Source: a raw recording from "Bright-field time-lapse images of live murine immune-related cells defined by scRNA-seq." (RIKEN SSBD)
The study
The depositors filmed single live mouse cells in bright field, then isolated each with an automated cell picker and profiled it by single-cell RNA sequencing, which assigned its type. One set covers three cell lines (T cell, leukemia, hematopoietic progenitor); the other covers primary blood CD4+ T, CD8+ T and B cells.

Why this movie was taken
It is one of many recordings, made to pair live-cell images with a sequencing-defined type, and was not chosen for any event. It shows one cell typed as the T cell line; the three lines were probably imaged as a mixture (inferred from the file name). No treatment or control is recorded; medium, temperature and substrate are unknown. Greyscale transmitted light, Nikon Ti2-E, 20x objective, one focal plane; brightness is optical contrast and depends on focus, with no reporter. 30 frames, 1 min apart, 0 to 29 min. The field is 32 x 32 µm, enlarged 4x from 100 x 100 px (0.08 µm per pixel as shown), with fixed contrast and no frames dropped or averaged. The crop appears re-centred on the cell in each frame, so travel across the dish cannot be read. Any other cell in view is of unknown type.

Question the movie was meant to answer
What do the outline, size and internal texture of a live cell of this type look like in bright field, and do they change over 29 min?

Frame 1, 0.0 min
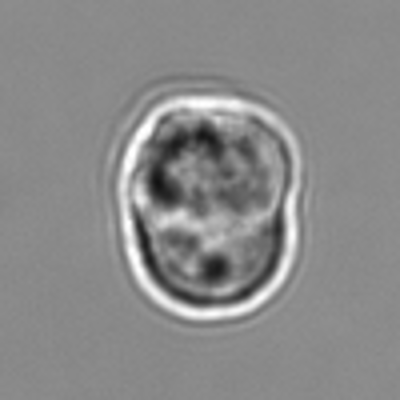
This is a single mouse cell that sequencing later typed as the T cell line. Such a cell has a large nucleus in a fairly thin cytoplasm holding mitochondria, vesicles and lysosomes, all enclosed by a membrane over a contractile actin-myosin cortex. In other lymphocytes, cortical tension rounds the cell, while local actin growth or contraction pushes out protrusions or pinches in waists, and microtubules gather organelles around the centrosome. The recording applies no known stimulus; it asks how much outline, size and interior vary in half an hour in an undisturbed cell.

At the start, the cell appears intact, with a continuous, smooth border and no blebs. It measures roughly 14 by 18 µm including its bright rim, much larger than a resting blood T cell and consistent with a growing, cycling line. It is not a simple sphere: a shallow waist on one flank separates a broad, coarsely granular part from a smoother, rounded end. The dark clumps in the granular part are probably clustered organelles, though a nucleus with dense chromatin could look similar. The compact dark body in the smoother end could be a nucleolus, vesicle or lipid droplet. The waist could reflect cortical contraction, polarisation or late division; one frame cannot decide.

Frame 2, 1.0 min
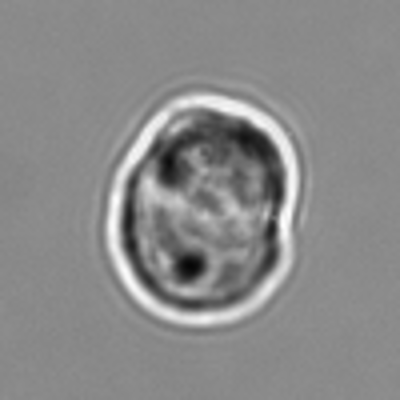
The T cell remodels its outline noticeably within a minute, without any clear change in overall size. The notch on one flank is sharper and sits nearer the smoother end, while the opposite flank has gained a shallow bend. The granular part has narrowed and the smoother part has broadened.

Some of this may be the whole cell turning. The notch, the dark clumps and the compact dark body, which moves about 2 µm, all shift in the same rotational sense. A weakly attached cell could turn passively, but turning alone would not sharpen the notch or add the bend on the other side, so local cortical contraction, with cytoplasm squeezed from one part to the other, is probably also at work. Tilting could still mimic part of this.

The compact body persists as a discrete structure; its darker look may be focus. Two roughly opposed indentations keep division possible, but no partition or continuous furrow crosses the cell, so polarisation remains at least as likely.

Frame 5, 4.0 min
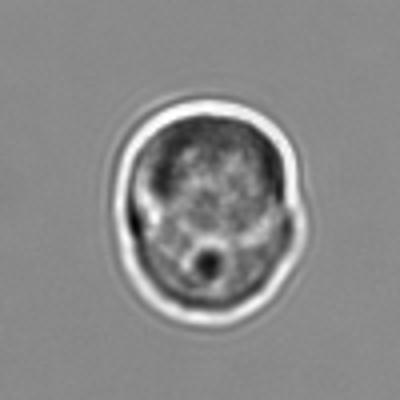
The T cell rocks in place while it keeps reshaping its surface, without changing clearly in size. Between 3 and 4 min the compact body swings about 25° back round the cell, the surrounding texture about 20° and the long axis about 14°, all in one sense and opposite to the turn of the first minute. A weakly held cell pivoting as a whole explains this better than transport of one organelle.

The cortex changes as well. The bend on the flank opposite the notch relaxes within a minute, while the notch persists, and by 4 min the smoother end bulges beside it as a small shoulder. Losing one indentation while keeping the other weakens the case for a division furrow and fits local, reversible contraction better.

By 4 min the interior again looks much as at the start, with a granular, rounded domain set off by a pale curved boundary from a cap of smoother cytoplasm. The domain could be the nucleus, as a rounded contour with a dark centre was briefly visible at 2 min, but tilt and focus prevent certainty. The compact body lies beyond that boundary; if the domain is the nucleus, the body is probably a vesicle or lipid droplet, not a nucleolus.

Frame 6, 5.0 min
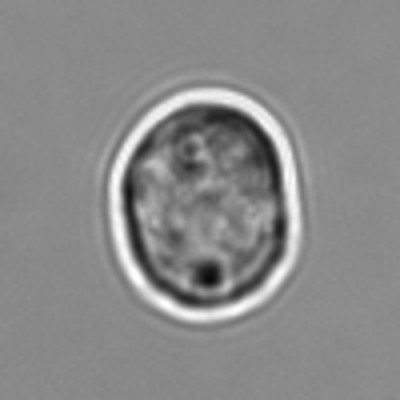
The T cell has released the notch that had persisted since the start. The flank is now almost straight, the small shoulder has flattened, and the whole cell forms a smooth oval, perhaps 1 µm longer at similar width. Probably the contracted patch of cortex relaxed and tension evened out, letting cytoplasm fill the dip. A division furrow would normally deepen, so division now looks unlikely as the cause of the waist, although a roll of the cell could have turned the notch out of profile.

The interior changes as much as the outline. The dark clump along one flank and the pale curved boundary are gone, replaced by finer, more even granules and a small ring-like structure, possibly a vesicle or nucleolus. Such a broad change in a minute suggests tilting or a focus shift as well as organelle movement, and it weakens the earlier reading of the rounded domain as the nucleus. The compact body persists, slightly nearer the end of the cell.

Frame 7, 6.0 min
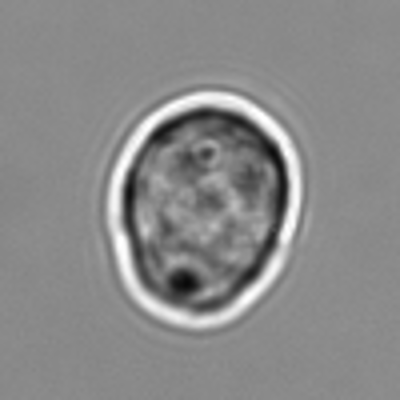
The T cell probably turns as a whole, while its outline also reshapes. The compact body shifts about 2 µm sideways along its end of the cell, while the small ring-like structure at the opposite end moves about 1.4 µm the other way, so the line between them swings about 18°. The long axis and the outline turn about 12° in the same sense. One pivoting cell explains these shared shifts better than two organelles being transported independently, although the contents may turn slightly more than the border.

The cortex remodels at the same time. The shoulder on one flank flattens into a slant and a faint dip appears on the opposite flank, so the end holding the compact body becomes narrower, while overall size stays about the same. Local cortical contraction probably narrows this end, although a tilted, uneven cell could also change its profile.

The ring is now sharper, with a dark centre, which favours a rounded vesicle or droplet coming nearer focus, though a nucleolus remains possible. The renewed, shallow narrowing is too slight to revive division as an explanation.

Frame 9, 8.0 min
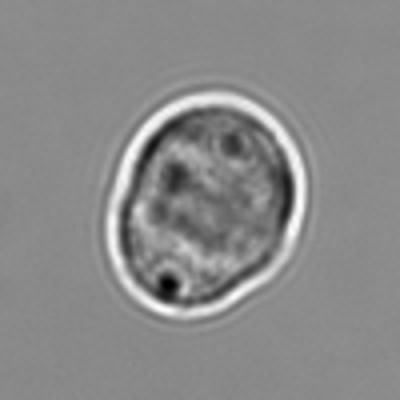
The T cell probably keeps turning as a whole while its cortex dents and recovers within a minute. The line between the compact body and the ring turns by about 15°, mostly in the last minute, and the long axis turns about 13° in the same sense. The line also lengthens from about 10.4 to 12.5 µm. A flat, rigid rotation would preserve that distance, so the cell is probably tilting or the two organelles are moving separately as well.

A flattening near the ring-like structure appears at 7 min and is gone by 8 min, while the tapered end first rounds out and then gains a dip on one flank, with a shallower one opposite. Contractile patches that form and relax at different sites would explain this, although rolling also alters the profile. Overall size stays similar, and such shifting indentations still do not resemble a division furrow.

A finely textured central domain reappears, edged by dark clumps and a pale zone, so the nuclear reading regains some support. The ring lies outside it, favouring a vesicle or droplet over a nucleolus.

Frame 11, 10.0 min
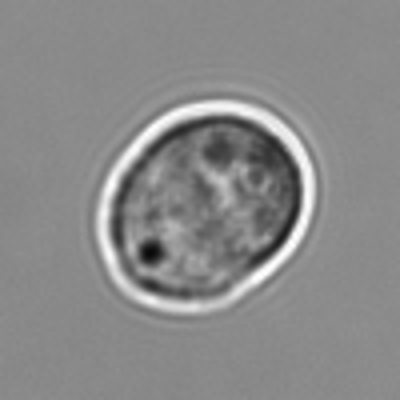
The T cell is still turning, probably as a whole, while its cortex continues to remodel. The line from the compact body to the ring-like structure swings about 30° in 2 min, at a similar rate each minute, and the line to the main dark clump swings by nearly the same amount. The long axis turns about 24° in the same sense, but almost all of it between 9 and 10 min. The outline may lag because it rounds out at 9 min and so marks the cell's orientation poorly, or because the contents move first and the border follows. Weak attachment or cortical forces against the dish could drive the turning.

Turning in the plane is not the full story. The body-to-ring distance falls back to about 10.5 µm, and the ring becomes fainter, which fits tilt, although organelles may also move separately. The dip near the tapered end smooths out by 9 min as another flank flattens, then a shallow dip returns by 10 min, consistent with transient contraction. The central domain loses its edge again, leaving the nucleus unresolved.

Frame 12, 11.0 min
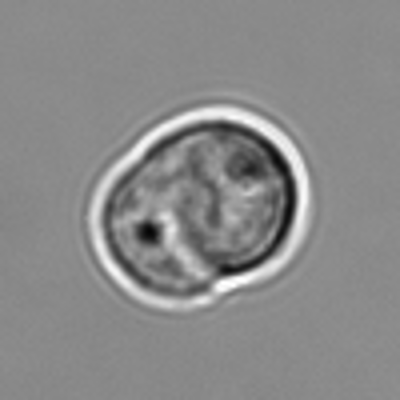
The T cell has pinched sharply within a minute: the shallow dip becomes a clear notch, and the opposite flank flattens or bends in weakly. Local actin-myosin contraction is probably redistributing cytoplasm between a broad, rounded part and a smaller end holding the compact body. The projected area falls by about 6%, so some cytoplasm may also have shifted vertically, or the cell tilted. A pale band runs about 5-6 µm inward from the notch. It could be a membrane fold or organelle-poor cytoplasm beside the nucleus, with focus affecting its contrast. Paired indentations briefly revive division as a possibility, but the band does not cross the cell and earlier notches relaxed, so a reversible constriction still fits better.

The cell keeps turning in the same sense. The compact body moves about 1.6 µm and swings about 15° round the cell centre, and the outline turns about 14°, so whole-cell turning explains much of this minute. The line from the body to what appears to be the main dark clump swings more, about 24°, partly because the body is also drawn about 1 µm inward. The ring can no longer be followed securely, which fits tilt or separate organelle movement.

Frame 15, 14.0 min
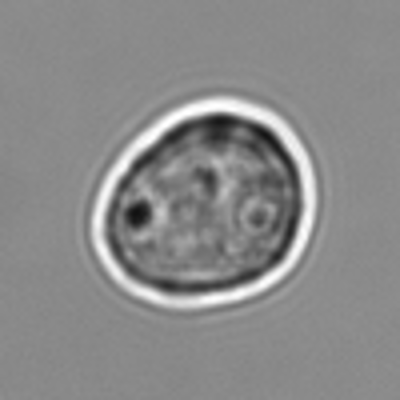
The T cell relaxes its constriction and starts to round up, mostly between 12 and 13 min, when its projected area also recovers by about 7%. The pinch first shifts: by 12 min the sharp notch has softened while the opposite indentation has deepened, and the pale band extends almost across the cell, curving between the compact body and the rounded central domain. By 13 min the notch is gone and only a short pale patch remains beside the compact body. The opposite indentation is slower: it is still a shallow dip at 13 min and a flattened flank at 14 min. A dividing cell would keep such a partition, so this further weakens division. The band was probably organelle-poor cytoplasm or a fold beside the nucleus, and its loss fits cortical tension easing so that cytoplasm could redistribute.

The ring-like structure, probably the same one, is clear again at 13 min as the notch vanishes, so tilting probably contributed. Turning seems to slow: the line from body to ring swings only 6-8° in the last minute, at a nearly constant 9.7 µm. Both structures persist as the surrounding texture changes.

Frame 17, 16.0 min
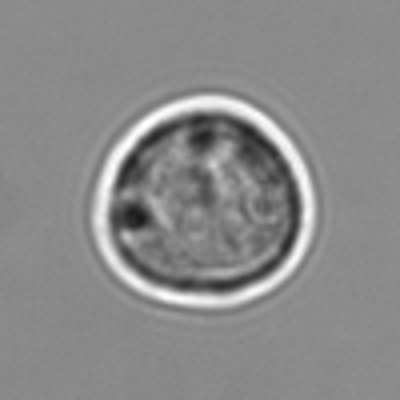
The T cell finishes rounding up, mostly between 15 and 16 min. The flank beside the compact body is still flattened at 15 min. By 16 min it bulges outward and a faint dip on the opposite flank has almost gone, leaving a nearly circular outline of similar overall size. Probably the last locally contracted cortex relaxed and tension evened out.

Turning in the original sense has stopped and begins to reverse: the body-to-ring line swings only about 2° one way, then about 8° back, and the surrounding texture turns back by a similar 10°. The line's length grows from about 9.7 to 10.5 µm, and the ring fades with its dark centre, which fits slight tilt or separate vertical movement of the two structures.

The compact body is blurred toward the cell border, but its centre still lies about 3 µm from the rim, as at 14 min, so it has not clearly moved outward. A short pale streak separates it from the central domain, where the earlier band ran. This streak may mark the nuclear edge, but it does not cross the cell, so division gains no support.

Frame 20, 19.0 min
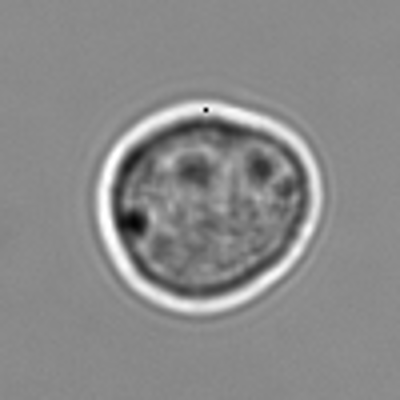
The T cell first swings back, then probably rolls. From 16 to 17 min it turns about 15° in the plane, opposite to its usual sense, with body-to-ring line, texture and outline all reversing; added to the previous minute, the line has swung back about 24°. The compact body reaches the border as it does so. A weakly held cell that pivots either way fits this better than steady one-way rotation. Turning then resumes slowly in the usual sense, by about 7° to 19 min.

Between 17 and 19 min, the dark clump between the body and the ring leaves the border and moves about 3 µm inward, and the dark patch beside the ring moves about 1.5 µm inward too. The body stays close to the border, while the ring drifts to the opposite edge. A roll about an axis through body and ring would explain this more simply than separate transport, although their distance reaches about 12.5 µm, so some independent movement or tilt remains likely.

The rounded outline is short-lived: by 19 min two opposed flanks are flattened, one faintly dipped, so the ring-bearing end tapers at similar overall size. Renewed cortical contraction could cause this, or an uneven cell rolling into profile. The pale streak fades, leaving the nuclear edge unresolved.

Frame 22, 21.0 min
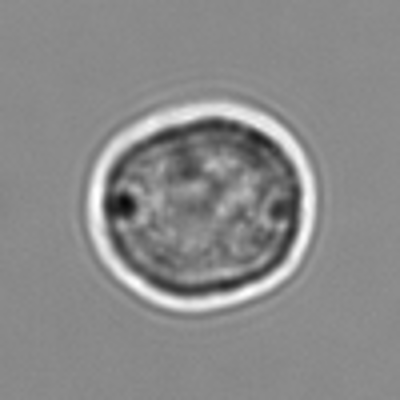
The T cell has shifted from rolling back to turning in the plane. The line from the compact body to the ring-like structure swings about 15°, mostly between 20 and 21 min, while its length stays at 12.1-12.4 µm. Both structures remain near opposite borders, so whole-cell turning explains them better than independent transport. The dark clump, however, stays almost in place and fades, and the patch beside the ring is lost by 20 min. They probably left focus by slight tilt or dispersed, so their fading alone does not show that the roll continued.

The cortex also keeps remodelling. The flattened flank beside the ring fills out, while by 21 min a shallow flattening forms on the same side nearer the compact body, opposite to the direction of turning. Turning alone does not explain this shift; local relaxation and contraction probably contribute. The ring-bearing end broadens at similar overall size. The nuclear edge remains unresolved, and no furrow appears.

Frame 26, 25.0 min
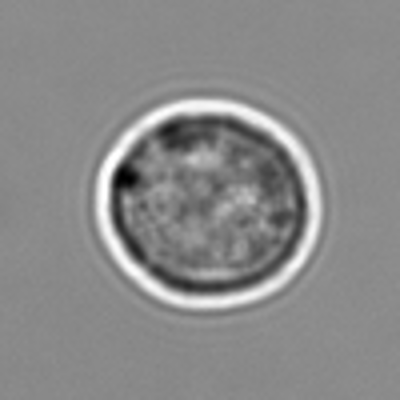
The T cell keeps turning in the same sense, more slowly. The line from the compact body to the ring-like structure swings about 13° in 4 min, fastest between 22 and 23 min, while its length stays within about 12.5-12.9 µm. That constancy favours the whole cell turning over separate transport.

The dark clump behaves differently. After 23 min it moves roughly 2 µm outward and by 25 min lies spread along the border, against the direction expected from turning. This reverses its inward shift at 17-19 min, so the cell may be rolling back about the body-to-ring axis. Organelle movement could also contribute.

The cortex tightens and relaxes again: both flanks beside the compact body flatten by 22 min, briefly making that end pointed. A shallow dip then forms near the ring at 23-24 min and largely fills by 25 min, leaving a rounder cell of similar size. The nucleus stays unresolved.

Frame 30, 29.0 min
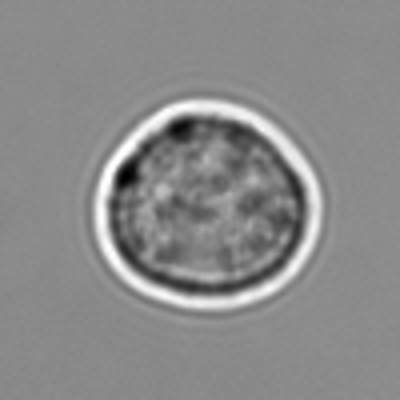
The T cell now rocks in place rather than turning steadily. The compact body, the dark clump and the patch at the opposite end (the ring is no longer distinct within it) shift roughly 10° together by 27 min, then return by 29 min. Their shared reversal favours a weakly held whole cell pivoting over separate organelle transport.

The clump also moves about 1 µm inward by 26 min, then returns to the border by 28 min. This weakens the earlier idea of a sustained roll back, and fits wobbling or local organelle movement. Coarser central texture by 29 min could reflect the same tilt; the nucleus stays unresolved.

The cortex still remodels: a dip beside the compact body at 26 min eases by 27 min, and flattening then appears elsewhere. By 29 min two flattened flanks meet in a blunt corner, probably through local contraction. Over the recording, outline and texture vary within minutes, but from 16 min on the cell is rounder than in the first 10 min and covers about 5% more area. That could be slight flattening or spreading, tilt or focus, and does not show growth. No division or bleb is seen.

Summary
This cell, typed as the T cell line, keeps reshaping without visible division or blebbing. In lymphocytes, the actomyosin cortex sets surface tension (in cytotoxic T cells, losing cortical actin lowers it; PMC7028084), and local contraction can dent the surface. That probably explains the notches here, though nothing labels the cortex and rolling also changes the profile. The cell starts with a waist (0-4 min), relaxes into a smooth oval (5 min), and dents shallowly several times. It pinches sharply at 11 min, with a pale band running inward from the notch and a projected area about 6% smaller. The band nearly crosses the cell at 12 min, but notch and band are essentially gone by 13 min, which argues against a division furrow. The opposite flank fills out only by 16 min, when the cell is nearly circular; later dents are milder.

The cell also turns, mostly in one sense and up to about 15-18° per minute, with outline and contents largely moving together. It is not steady: it swings back about 20-25° at 3-4 min and again at 15-17 min, probably rolls at 17-19 min, and rocks at 25-29 min. Pivoting on a weak attachment explains most of this, with some separate organelle movement likely.

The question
The movie answers this partly. The outline clearly varies within minutes: waisted at 0 min, oval at 5, notched at 11, nearly round at 16 and blunt-cornered at 29. The cell measures about 14 by 18 µm at first and 17 by 18 µm at the end, including the bright rim. It is rounder in the second half, and its projected area is about 5% larger than in the first 10 min, but flattening, rolling or focus could cause that, so volume is unknown. The interior shifts from coarse clumps (0 min) to finer granules (5 min) and partly back (29 min), while one compact dark body persists. Focus and tilt confound texture, and the nucleus is never resolved. One cell cannot show what is typical: of two other cells of this line in the dataset, one repeatedly pushes out protrusions and one only dents shallowly.

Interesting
1. Reversible pinching (11-13 min). The cortex may contract in brief local episodes, perhaps as abortive polarisation. I am confident that the shape changed, moderately that contraction caused it. Imaging labelled myosin and actin, with and without a myosin inhibitor such as para-nitroblebbistatin, would test this; a DNA dye would show whether the pale band borders the nucleus.

2. Biased but reversible turning. The line from the compact body to the ring-like structure swings roughly 105° in one sense between 5 and 15 min, about 24° back by 17 min, then about 35° forward again by 25 min, if the ring is the same structure throughout. The cell could be pivoting on a small adhesion or drifting in flow; the reversals argue against steady flow alone. The shallowly denting cell of the same line shows mostly small steps in either direction, so the bias may not be general. I am fairly sure of the turning, unsure of the cause. Non-adhesive and integrin-ligand surfaces, and fast 3D imaging, would separate these.

3. A compact body that comes and goes at the border. Its centre lies about 4 µm from the rim at 1-4 min, 2 µm at 8-9 min, 4 µm again during the pinch, and 1.5 µm from 22 min. It could be a lipid droplet or lysosome moving outward, or tilt could place it there; the return inward favours a share for tilt or deformation. Its persistence is clear, its identity a guess. Lipid and lysosome dyes with z-stacks would decide.

